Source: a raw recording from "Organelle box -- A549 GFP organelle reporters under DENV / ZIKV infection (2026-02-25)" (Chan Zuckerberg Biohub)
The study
Live A549 human lung adenocarcinoma cells, each well carrying one GFP-tagged organelle marker, were imaged in 3D on a spinning-disk confocal in two uninfected wells, a Dengue-virus well and a Zika-virus well. The archive gives no dose.

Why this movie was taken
It is one of nine fields from Dengue-virus well C2 with the MAP1LC3B marker, part of a systematic collection and not chosen for what it shows. Zika (D2) and uninfected (A2, B2) wells were filmed the same way. Left: GFP-tagged MAP1LC3B, a marker for autophagosomes, as a maximum projection that may not span the whole cell depth; gamma 0.7, fixed contrast, brightest parts can saturate. Right: label-free phase, one plane. No channel reports which cells are infected. Four frames, at 0, 6, 12 and 18 h after the first; filming began a few hours after virus was added. 0.352 µm per pixel. Cells can move, divide or detach unseen between frames. Bleaching, drift and focus are uncorrected. Fields of one well may overlap and are not independent replicates.

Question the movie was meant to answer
Do the distribution and brightness of the MAP1LC3B reporter, and the shape and number of cells, change over 18 h in a Dengue-virus-exposed well, and does any change differ from the uninfected and Zika-virus wells?

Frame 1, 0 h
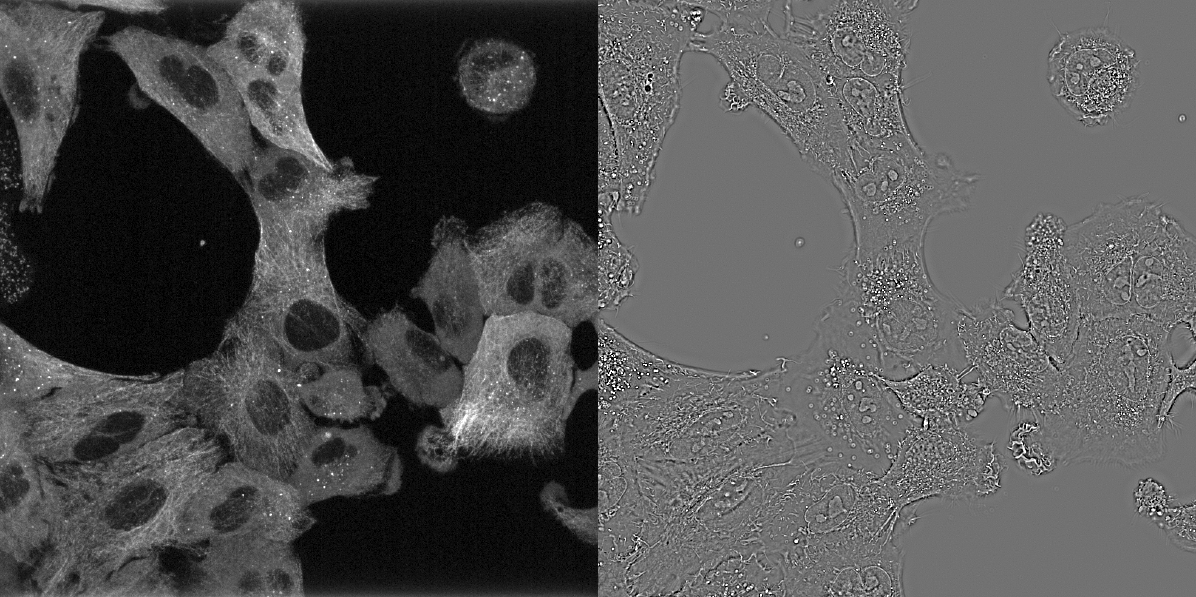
These A549 lung epithelial cells carry GFP-tagged MAP1LC3B, a small protein held in the cytosol until autophagy calls on it. In other work, the conjugation machinery attaches LC3 to phosphatidylethanolamine on growing autophagosome membranes, which gather cargo and fuse with lysosomes. Puncta therefore reflect a balance between formation and clearance, and their number alone does not measure flux. Dengue virus, an RNA virus that replicates on invaginated ER, is known to engage autophagy and lipid-droplet breakdown [PMC3185800], so the experiment asks whether the reporter's pattern or the cells' health shifts over 18 h.

Now, a few hours after virus addition, most cells look well attached and autophagosome load appears low. The reporter is mostly diffuse in the cytoplasm and weaker in nuclei, with only scattered puncta. In several cells it also follows fine filaments, probably microtubules, which LC3 is known to bind. Its level varies between neighbours, probably from uneven expression; at the left edge, granular cell margins show fine puncta with almost no diffuse reporter. Cells spread in a loose, subconfluent sheet, with smooth concave edges that suggest tension around the open gap. One isolated cell is rounded and carries brighter puncta. Its intact nucleus with nucleoli shows it is not in mitosis, and a thin skirt with fine fibres anchors it, so it is attached but poorly spread, perhaps for lack of neighbours or from stress. Nothing identifies infected cells, so this is an early reference state rather than an uninfected baseline.

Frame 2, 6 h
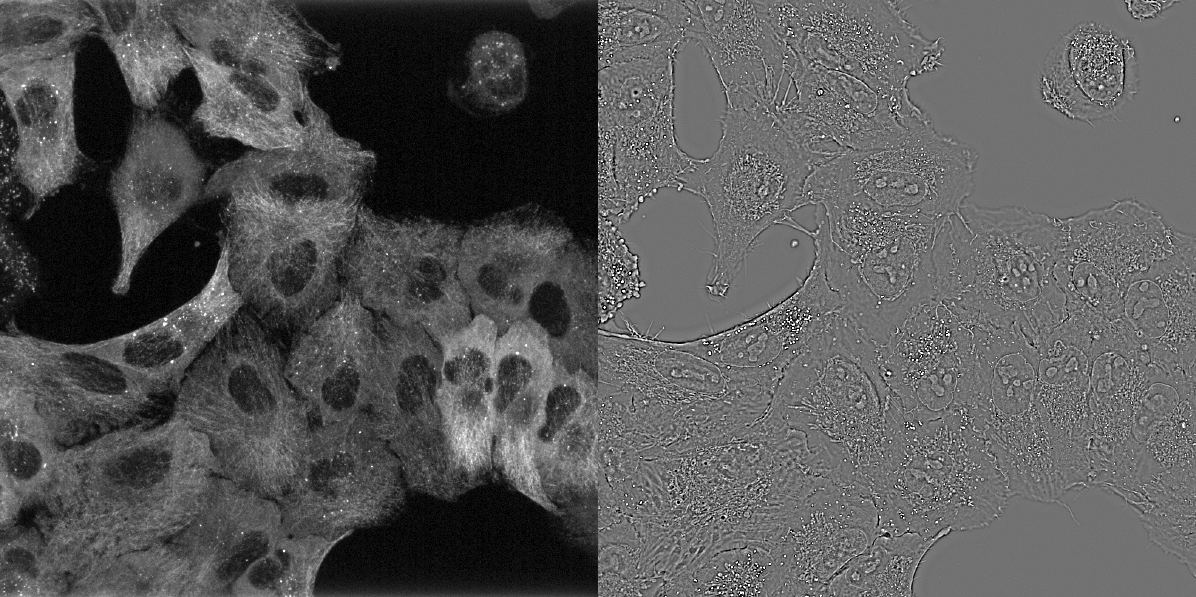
The A549 cells are still migrating and spreading, and they are knitting the sheet together rather than showing virus-induced damage. Reporter-bearing cells now cover about 77% of the field, up from 63%. The central strand and the right-hand island, only loosely joined before, now form one continuous layer. Other cells have moved into the large gap and narrowed it; one reaches a long, narrow process into the open space, a sign of active crawling, though a single time point cannot say whether the process is advancing or retracting. Two equally bright neighbours now lie near where a single bright cell sat; they are probably daughters of an unseen division, though migration could also bring them together.

MAP1LC3B remains mainly diffuse and filamentous, and the density of distinct puncta across the sheet has not risen. One stretched cell at the gap margin has larger, brighter puncta, which could mean more autophagosome formation, slower lysosomal clearance or reporter aggregates. A cell along the same margin already carried some at 0 h and may be the same one, so this need not be new. Infection cannot be assigned to it. The isolated cell is still rounded, punctate and about 30 µm across on its thin skirt, so it has neither divided nor spread in 6 h.

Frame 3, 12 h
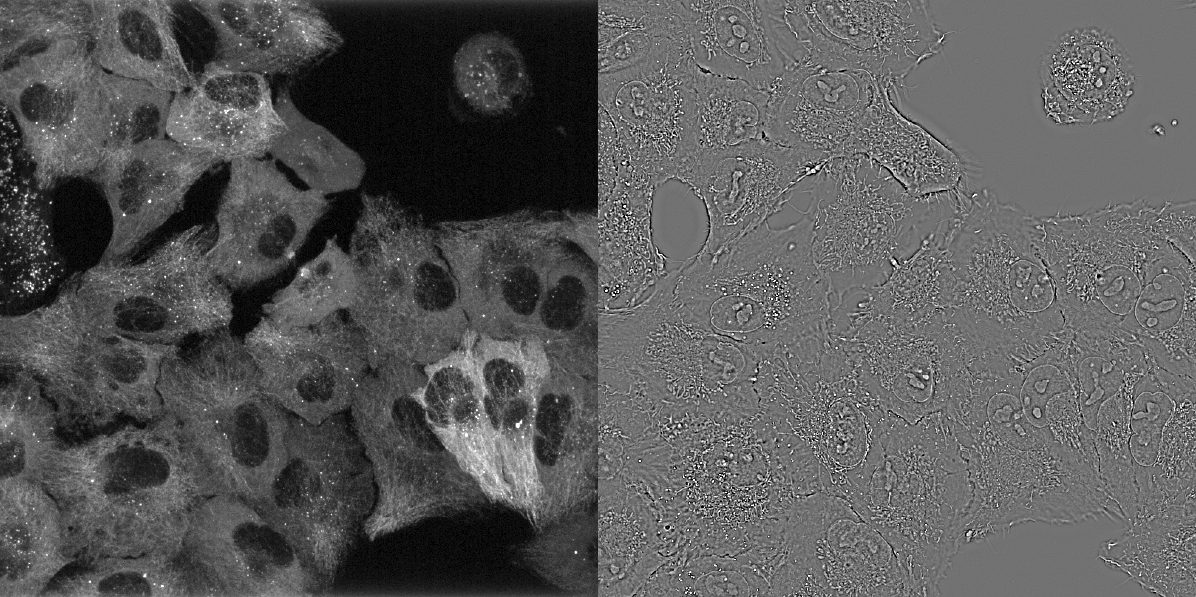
The A549 sheet keeps closing, and autophagosome-like puncta are now easier to find in several of its cells. Cells have crawled into the large gap, leaving one rounded hole and narrow clefts; some clefts that lack reporter show cell texture in phase, so thin or weakly expressing cells probably cover them. Division probably adds cells too: across one cleft, a cell and a small, evenly labelled neighbour each carry a bright body facing the other, beside a phase-dense knot. This resembles midbody material left after cytokinesis, although the division itself fell between frames. Most cells remain spread, without widespread rounding or loss.

Cells around the former gap carry more distinct MAP1LC3B puncta, several beside nuclei, over a still diffuse and filamentous pool. The bright pair remains together, consistent with sisters, and now also holds clusters beside its nuclei. This could reflect more autophagosome formation, slower lysosomal clearance or different cells moving into view. At the left edge, a granular cell that was already punctate at 6 h has flattened into view with dense bright puncta and almost no diffuse reporter. Strong LC3 recruitment is possible, but so is autofluorescent lysosomal material in a cell expressing little reporter. The isolated cell stays rounded and punctate. None of this identifies infection.

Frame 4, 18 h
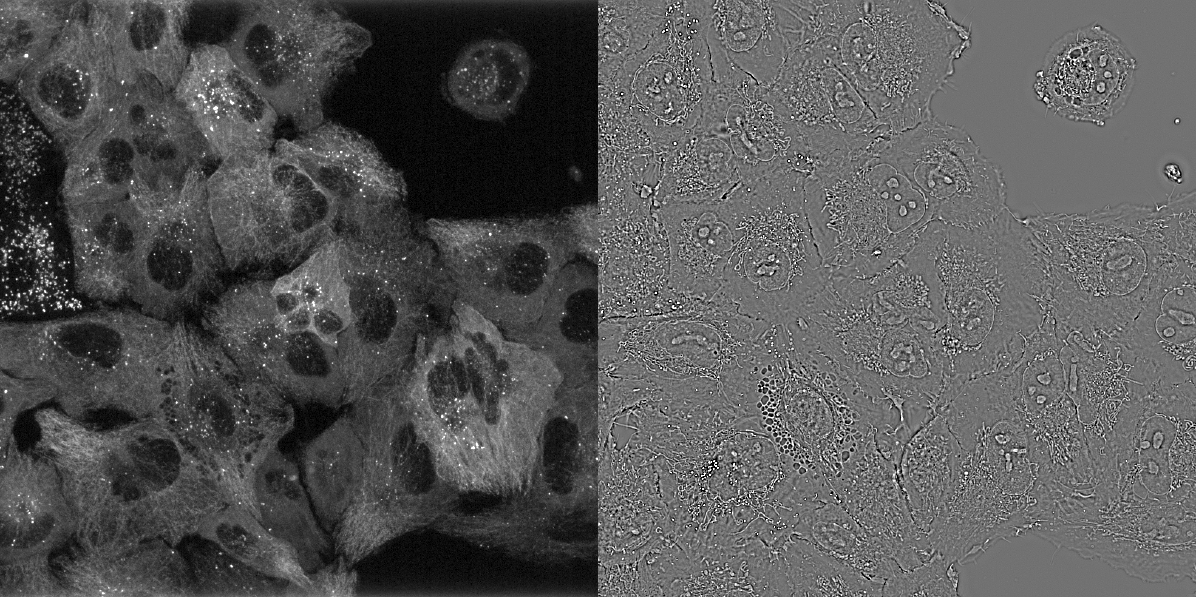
The A549 cells have closed the large interior gap, partly because the reporter-poor left-edge cell has spread against its neighbours, and some cells now hold larger, brighter clusters of MAP1LC3B puncta. The clearest is a strongly expressing cell near the top, probably the bright cell there at 12 h, with clusters beside its nucleus. Late autophagosomes and lysosomes are known to gather there, so slower clearance, more formation or reporter aggregation could explain it. The bright pair also gains clusters. Neighbours remain mostly diffuse and filamentous, but this pool is about a fifth dimmer across the field, from lower reporter levels, thinner cells, bleaching or focus. The left-edge cell's puncta look brighter, still with little diffuse reporter.

One lower cell has filled with round bodies about 1.5–3 µm wide around its nucleus. They exclude MAP1LC3B and look optically lighter than the cytoplasm, opposite to dense nucleoli, so fluid vacuoles fit better than lipid droplets; the cell at that place at 12 h lacked them. The isolated cell, still rounded, also has clear vacuoles. A small bright central cell, probably the small member of the 12 h pair, has several dark compartments, some with nucleolus-like bodies, so its nucleus is probably multilobed or fragmented. Beside the vacuolated cell, two compact, evenly labelled cells face each other across a cleft, probably newly divided.

Most cells remain spread, without widespread death. Dengue could contribute, but crowding, nutrient depletion or imaging stress could too.

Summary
A549 cells keep a cytosolic pool of MAP1LC3B that autophagy draws onto membranes, so puncta reflect autophagosome formation balanced against lysosomal clearance. At 0 h the reporter was mostly diffuse and filamentous, probably partly along microtubules, with sparse puncta in a loose sheet broken by gaps. By 6 h cells had crawled into the gaps and joined the separate groups, and puncta stood out in one stretched gap-margin cell. By 12 h several cells around the closing gap held distinct puncta. By 18 h the interior gap was closed and some cells carried larger, brighter clusters, often beside nuclei, while neighbours stayed mainly diffuse, though dimmer. The left-edge cell, with fine puncta and little diffuse reporter from 0 h, showed much brighter puncta by 18 h. The sheet filled by migration, spreading and probably division, since pairs resembling new daughters appear at 12 and 18 h. One lower cell became vacuolated by 18 h. Most cells stayed spread, and one isolated interphase cell remained rounded throughout.

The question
This movie answers partly. Reporter-bearing cells covered 63, 77, 84 and 88% of the field at 0, 6, 12 and 18 h, without widespread rounding or loss. Leaving out the left-edge cell, distinct puncta went from about 5 per 1000 µm² of cell area (0 and 6 h) to 6 (12 h) and 8 (18 h), concentrated in a subset of cells. The diffuse signal held until 12 h, then fell about a fifth. Cell number appears to rise, but cells cross the field edges. For comparison, three uninfected fields from two wells also filled in, and held about 5–10 puncta per 1000 µm² at 18 h; theirs fell or stayed level rather than rising. A second Dengue field rose slightly to about 7, and one Zika field rose from 6 to 11. Diffuse signal also fell in one uninfected field, the other Dengue field and the Zika field. The late Dengue level therefore lies inside the uninfected range, and the rise from a low start is at most a hint in so few fields. The Zika field alone of those compared showed repeated blebbing remnants of dying cells inside the sheet. No Dengue-specific effect is shown: infected cells are unmarked and puncta do not measure flux.

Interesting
1. The left-edge cell gains brightness in its puncta while showing almost no diffuse reporter, and flattens as more of it enters view. An uninfected field holds a similar cell, densely punctate with a diffuse pool that fades between 0 and 12 h, so this state does not need virus. LC3 trapped in poorly degrading compartments, or autofluorescent lysosomal material, could explain it. Imaging an empty channel and untagged cells, adding a lysosome dye, and comparing with and without bafilomycin would separate these.

2. One lower cell at 18 h is ringed by round bodies that exclude MAP1LC3B and look optically lighter than cytoplasm, as fluid vacuoles would, while lipid droplets should look dense. Another Dengue field also gains one heavily vacuolated cell by 18 h; the three uninfected fields show no such ring. Zika is known to cause vacuoles in neural progenitors [PMC9555206], but single cells cannot tie these to Dengue. Viral antigen staining with ER, endosome and neutral-lipid dyes would test this.

3. The bright pair looks merged in the reporter at 18 h, but a phase boundary runs between its nuclei, so it is probably still two cells; fusion is unlikely. Lobed nuclei appear here, in the small central cell and in a top cell at 0 h, and are common in uninfected fields too, so they probably reflect error-prone division in this tumour line. Nuclear and membrane labels with frequent imaging would confirm it.

